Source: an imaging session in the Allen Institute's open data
# Each familiar picture sets its own level of VIP activity in a running mouse

The mouse in this session worked for water for twenty minutes, then gave up and went on running for forty more while the same eight pictures kept flashing. Giving up made rather little difference to the VIP interneurons in its lateral visual area. The picture made a large one. While either of two pictures was being repeated, the cells were highly active, dipping after each flash and rebounding before the next. While another was repeated, most fell quiet, however fast the mouse ran.

VIP cells are often described as carriers of general news: the animal is moving, it has been rewarded, something unexpected has happened. In this patch of cortex, running, or the arousal that came with it, permitted them to be active, and the scene strongly shaped how active they were.

## The circuit and the experiment

VIP cells, named for the vasoactive intestinal peptide they make, are inhibitory neurons concentrated in the upper cortical layers. Other work shows that they mainly inhibit somatostatin interneurons, which in turn inhibit the dendrites of excitatory cells. Active VIP cells can therefore release excitatory cells from inhibition. Somatostatin cells also inhibit VIP cells, so the two compete. In primary visual cortex, VIP cells favour running and weak contrast, while somatostatin cells favour strong contrast (Millman and colleagues, eLife, 2020).

Here a four-month-old male mouse watched natural pictures flashed for a quarter of a second, with half a second of grey between flashes. One picture repeated for typically nine seconds and then changed. Licking after a change earned water. Occasionally a flash was left out. The mouse had met these pictures in 22 earlier sessions, and missing flashes in only two. Five minutes of blank grey came before and after the hour of flashes, and a 30-second film shown ten times closed the session.

The mouse caught 56 of 70 changes in the first twenty minutes, though it often licked too early. Afterwards it caught 2 of 232. It averaged 26 cm/s in both periods and was running 86% of the time.

A calcium indicator reported activity eleven times a second at four depths, from 75 to 300 µm, in the lateral visual area, a higher area next to primary visual cortex. Of 70 outlined objects, 40 looked like distinct cell bodies, and these are the cells described here. Nineteen were fibres or ambiguous shapes. Eleven were ghosts of cells at another depth, including eight of the twelve in the deepest plane.

Activity is given as the percentage by which fluorescence exceeded a cell's resting level, and differences are given in percentage points. Noise alone makes a silent cell read about 5%. Fluorescence lingers for about a second, so fresh calcium rises are a closer guide to when a cell fired. The pictures were not available to inspect, so they are called A to H, from most VIP activity to least.

## 1. The picture sets the average level

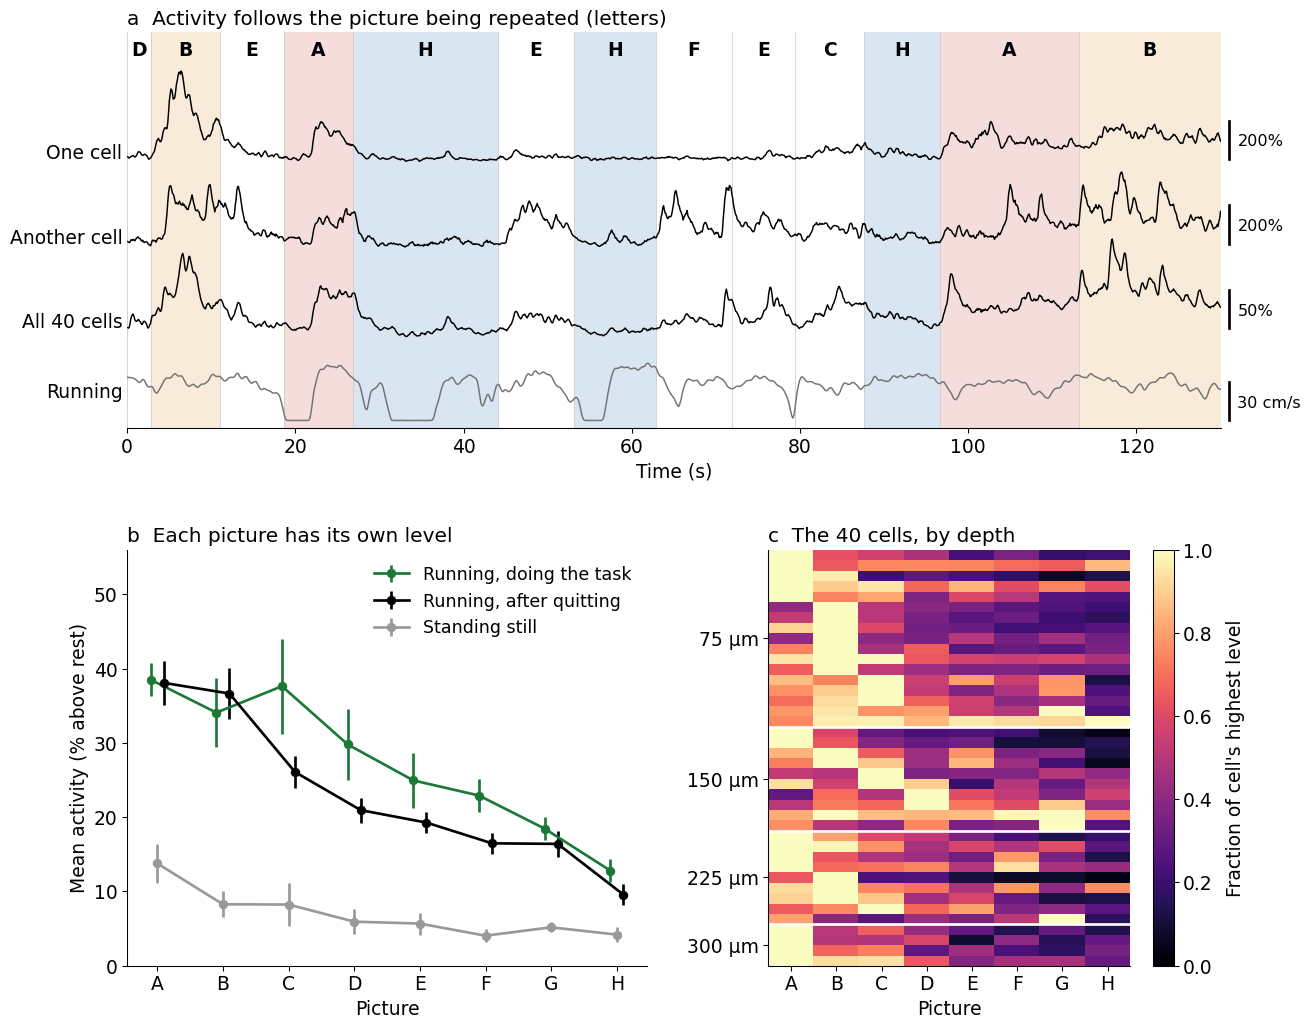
During running, the population averaged 38% under picture A, 36% under B, 29% under C, between 17 and 23% under the next four, and 10% under H. These levels are averages over pulsed activity. Fluorescence rippled by only five points with each flash, but fresh calcium rises fell by half to two-thirds and recovered before the next.

The picture mattered to 35 of the 40 cells, beyond what shuffling the pictures would produce, and the cells largely agreed. Of those 35, 25 were most active under A or B, and 21 were least active under H. At every depth A and B ranked high and H low. Some cells were sharply selective: the top cell in the figure averaged 143% under B and 5% under H.

Behaviour did not explain these differences. Running speed averaged 30 to 34 cm/s for every picture, and pupil width differed by about 3%. Picture identity predicted 37% of the variation in population activity between held-out stretches of running. Speed, pupil, gaze and sideways brain movement together predicted 1%. The differences also survived stronger subtraction of the glow from surrounding tissue.

The cells differed enough from one another to identify the picture. Their pattern late in a grey gap named the right one of eight 69% of the time, where chance is 12.5%. Their mean level alone managed 23%. Lingering calcium from earlier flashes contributes to this, but fresh calcium rises within the gap still gave 32%.

A likely mechanism is that each picture places different contrast and texture in the part of the visual field this cortex serves. Picture H might strongly drive somatostatin cells, which would hold down most nearby VIP cells together. Local excitatory inputs would add each cell's own preferences. Neither partner was recorded, so this is an inference.

## 2. Running opens the gate, and quitting the task leaves it open

When the mouse stood still, the population fell to 7%, close to silence. Running acted more like a switch than a dial. In the last forty minutes, pictures A and B gave 13% during stillness and 35 to 41% in every speed range, from a slow walk to a fast run. Picture H gave 6% during stillness and only 8 to 11% during running. While pictures were flashing, high activity thus needed both movement and a favourable picture.

Quitting changed much less. Pictures A and B gave nearly the same levels before and after. The other pictures lost between 2 and 12 points, but mostly while the mouse was still working: they averaged 32% in the first ten minutes, 19% in the next ten and 18% after it quit. The eight levels correlated at 0.89 between working and quitting. Patterns from the working period still identified the picture 59% of the time after the mouse had quit.

Acetylcholine released during locomotion is known to excite VIP cells, and it could lift them to where visual input controls their firing. This session cannot separate movement from arousal, however. Still periods were scarce, and the pupil was 15% narrower during them.

## 3. A missing flash prolongs a ramp that is already under way

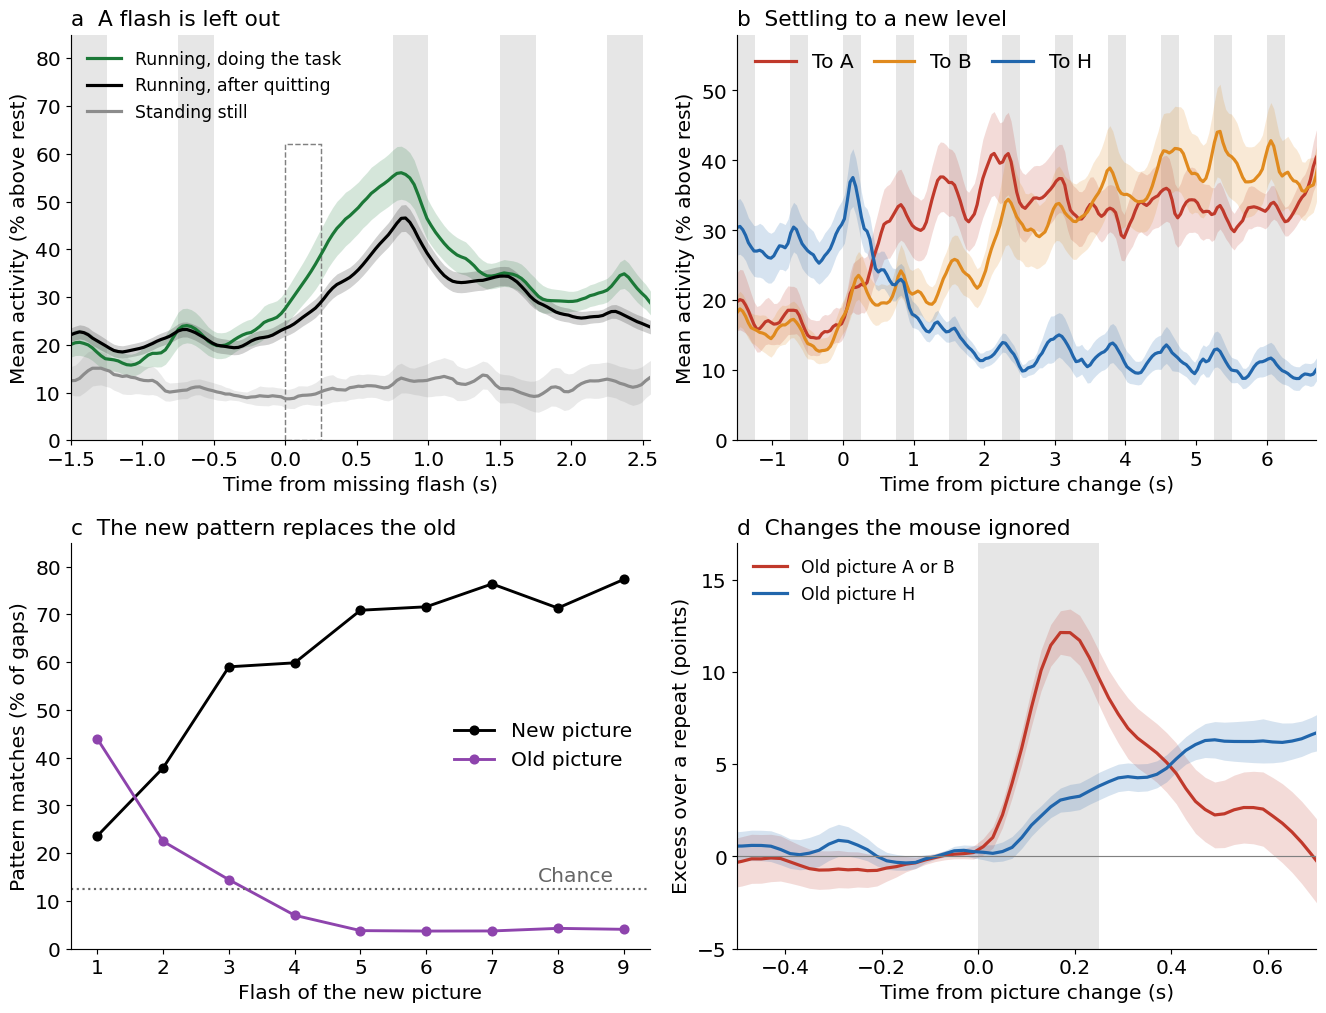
The cells showed the standard behaviour of VIP cells facing familiar pictures (Garrett and colleagues, eLife, 2020). Thirty-one of 40 ramped up during the grey gap, and the population turned downward within about a tenth of a second of the next flash. In the figure, grey bars mark flashes. The ramp was somewhat larger while the mouse worked, 6.5 points against 3.8, though a gradual drift of focus makes that comparison uncertain.

When a flash was left out, the climb continued for another 21 points until the next picture cut it off (panel a). Thirty-three cells took part, and none was significantly suppressed. The rise was 26 points while the mouse worked and 20 after it quit, not a reliable difference. In the twelve omissions during stillness it was only 3 points.

The response depended on the picture. The rise was 12 points under A, 35 under B and 23 under H, so one missing flash was enough to lift the cells out of their quietest state. Fresh calcium rises during an omission identified the picture about 27% of the time, twice chance, though less well towards its end. VIP omission responses have been reported to be unspecific (Najafi and colleagues, iScience, 2025). The modest specificity here may be an after-effect of the last flash rather than a prediction of the missing one.

The simplest mechanism for the climb is recovery from the suppression that each flash imposes. Electrical recordings in this task likewise show visual cortical firing ramping straight through the moment of omission (Nitzan and Buzsáki, Science Advances, 2025). A learned expectation could contribute, but these data do not require one.

## 4. Two pictures reach a similar level at different speeds

After a change to picture A, the population was close to its new level by the second flash. After a change to B, it had covered only 28% of the distance by then, and it kept climbing until the seventh flash, about four and a half seconds in (panel b). These measurements come from the last forty minutes, when drinking no longer interrupted running.

Slow calcium clearance is unlikely to explain the difference, because it appeared within the same cells. Twelve cells were well driven by both pictures. By the second flash they had completed 81% of their rise for A and 33% for B. Running stayed steady while activity under B grew. One guess is that B recruits both excitation and inhibition, and that the inhibition wears down with repetition.

The previous picture also left a trace (panel c). In the gap after the first new flash, the population resembled the old picture more often than the new one, 44% against 24%. By the fifth flash it matched the new one 71% of the time. Having just seen A or B added 20, 11 and 6 points during the first three flashes of the next picture. That halving with each flash is about as fast as calcium signals faded in these cells, so it is no evidence of a memory held in firing.

## 5. The cells register changes that the mouse ignores

After quitting, the mouse ran through 181 changes without stopping or licking. The VIP cells nevertheless gave a brief burst, about 5 points above their response to a repeat, peaking 0.2 seconds after the new picture appeared. It was significant in 21 cells. Sham changes, in which the picture stayed the same, gave no burst. The mouse slowed by about 2 cm/s at real changes, so it probably still saw them, but the burst was 4 points even when it did not slow.

Changes and omissions engaged the population differently. The size of a cell's change burst said nothing about the size of its omission response (correlation 0.04). That argues against one common surprise signal delivered to the cells for both events.

The burst averaged 8.5 points when the old picture was A or B, and 3 points, with no distinct peak, when it was H (panel d). Across all eight old pictures the effect was marginal, and the identity of the new picture had no reliable effect. Half or more of the gap between those extremes was accounted for by how active the cells were just before the change. Perhaps a new picture brings in excitatory inputs that have not yet adapted, and these have more effect on cells that are already firing. An indicator that amplifies signals in active cells could add to this. The mouse's success did not obviously depend on the old picture, though there were only about nine working trials for each.

## 6. Reward is followed by quiet

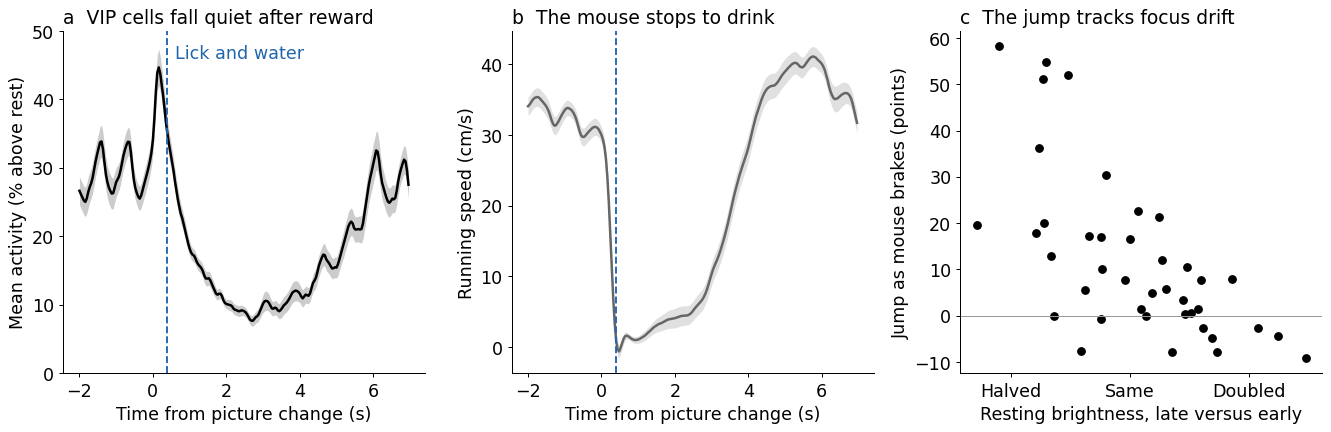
Reward activates most VIP cells across the cortex during early learning of an auditory task (Szadai and colleagues, eLife, 2022). No such activation appeared in this well-trained mouse. Across 58 earned rewards, activity fell from 29% beforehand to 10% one to three seconds afterwards. Thirty cells fell significantly and three rose slightly.

The mouse stopped to drink, and unrewarded stops later in the session brought activity to the same 10%. Loss of the running drive is therefore enough to explain the fall. A fully expected reward may simply add little, or stopping may have masked its effect.

The sharp peak just before the lick looks like a decision signal, but part of it is probably mechanical. The focus evidently drifted during the session, since 17 cells brightened or faded at rest by more than a factor of 1.5. Cells that faded over the hour jumped most when the mouse braked, and some that brightened over the hour dipped (panel c, correlation −0.67). Abrupt stops away from any picture change gave the same pattern. Braking apparently nudged the brain briefly back toward its earlier position. The burst to ignored changes showed no such relation (−0.13), which makes it the better evidence for a neural change response.

## 7. A blank screen matches the best pictures, and a film wears off in a minute

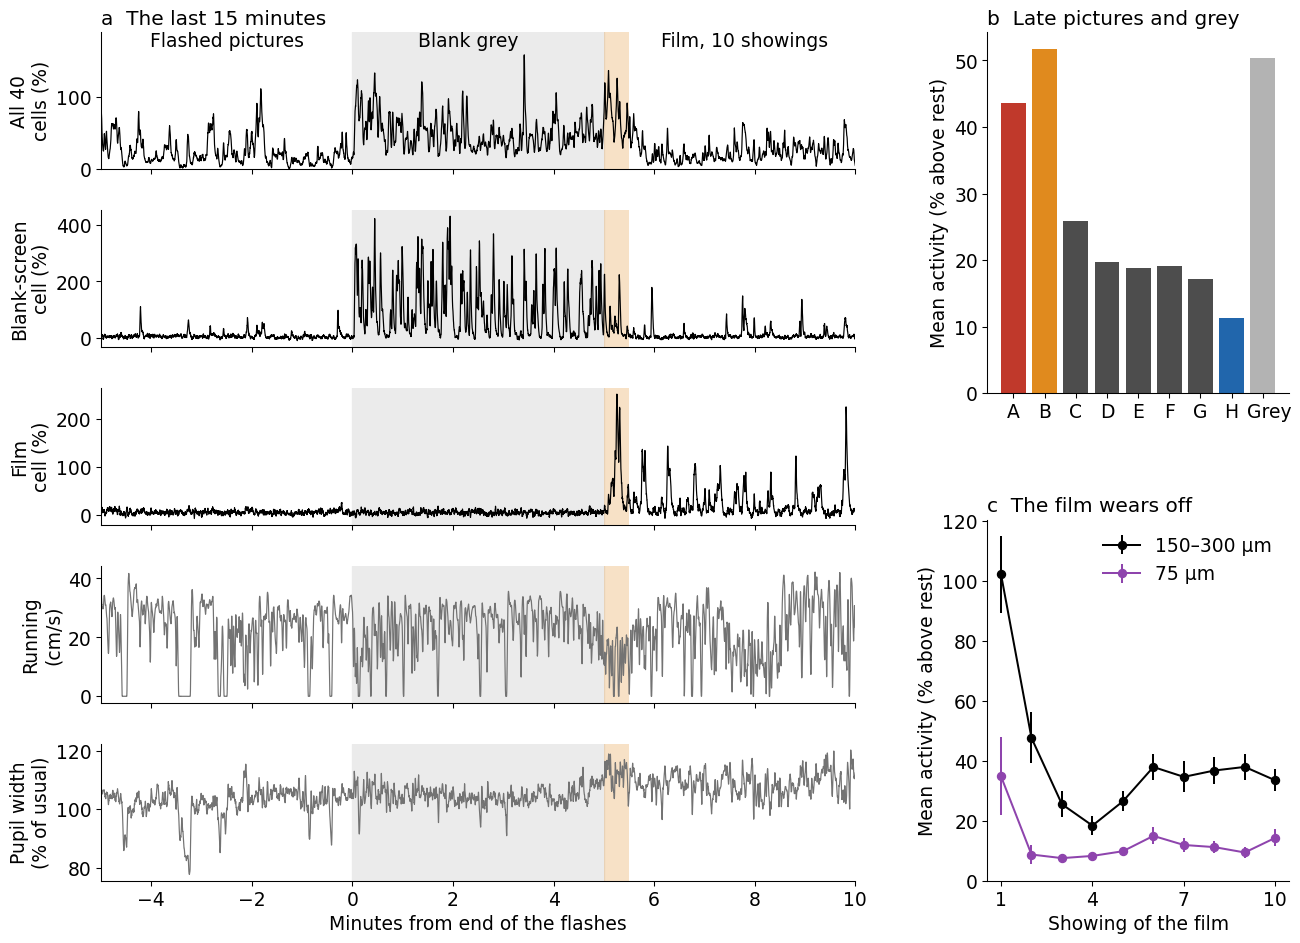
When the flashes ended, activity during running doubled, from 25% over the preceding twenty minutes to 50% on blank grey. It rose in 36 of 40 cells and stayed high for five minutes, with little change in speed or pupil. Late in the session A gave 44%, B 52% and H 11%. Measured against a blank screen, the two favoured pictures left the population on average about as active as it would have been, and the other six suppressed it.

This supports suppression as the source of the picture levels, with one reservation. The opening grey period was only slightly above the first minutes of flashes, 44% against 37%, and that difference was not consistent across cells.

During the first showing of the film the population averaged 73%, though only 22 of 40 cells were more active than on the preceding grey. Cells at 225 µm doubled their activity, while those at 75 µm did not rise. The fall that followed was far more general. The second showing gave 31%, and the remaining eight averaged 23%. Thirty-five cells declined. Cells at 75 µm were about a third as active as deeper ones, but both groups fell roughly threefold. The mouse ran more slowly during the first showing, 13 against 22 cm/s, so running cannot explain the high start. Its pupil was 3% wider, so arousal may contribute.

New pictures are known to drive VIP cells that familiar ones suppress (Garrett and colleagues, 2020), but this film routinely closes such sessions, so the mouse had probably seen it before. The closing grey also started high, at 80% in its first half-minute. Both may reflect a passing response to a switch of display, or ordinary adaptation. A larger surge, 154% in the first ten seconds of imaging, also faded over about a minute. Its cause is unknown.

Four cells stood out:

- One, at 150 µm, was almost purely a blank-screen cell. It averaged 149% and 99% in the two grey periods and 9% during the hour of flashes between them.
- Another at that depth was essentially silent for pictures, omissions and grey. It then responded on every showing of the film, 15 to 19 seconds in, with an average peak near 130%.
- A cell at 75 µm held between 56 and 102% under seven pictures and dropped to 13% under H. It signalled one picture by falling silent.
- Only one cell, again at 150 µm, was reliably excited just after flash onset when all pictures were pooled. It also had the largest change burst, 27 points.

These cells may belong to different VIP subtypes, or may just sample different inputs. The film cell shows that an hour of silence need not mean that a cell is unresponsive.

## 8. The cells fluctuate together, most strongly with their neighbours

After allowing for picture, running, pupil and sideways brain movement, the cells still rose and fell together from flash to flash. Pairs correlated at 0.14 on average, and 93% of pairs were positive. One fluctuation, in which all 40 cells moved the same way, carried 18% of the remaining variance, against 4% expected by chance. Heavy subtraction of the surrounding glow lowered the mean correlation only to 0.11.

The coupling was graded, without obvious separate teams. At the same depth, cells within a quarter of the field's width of each other correlated at 0.27, and those more than half a width apart at 0.14. Across depths the figures were 0.14 and 0.10. The shallowest cells were especially cohesive, at 0.23 against 0.12 for all other pairs. Cells with similar picture preferences shared more of their fluctuations, and pairs that were coupled during the flashes tended to be coupled on the blank screen too (correlation 0.62).

Coupling that persists without a stimulus suggests shared wiring. Common excitatory or neuromodulatory input would produce it. Direct links might also help, since some VIP cells release acetylcholine onto one another (Granger and colleagues, eLife, 2020).

## What this suggests about the circuit

In this one patch of cortex in one mouse, VIP activity combined three things: permission from running or arousal, an average level set by the scene, and brief additions when a flash went missing or the picture changed. All three persisted after the mouse stopped working for water.

If these cells disinhibit their excitatory neighbours, as they do elsewhere, then running does not release this cortex from inhibition by a fixed amount. The release would be strong for a blank screen and for some scenes, and almost absent for others. A reasonable guess is that it is greatest where the local image is weak and amplification is most useful. That predicts that somatostatin cells at this spot would rank the pictures in reverse, with H at the top, and that a patch serving another part of the visual field would rank them differently.

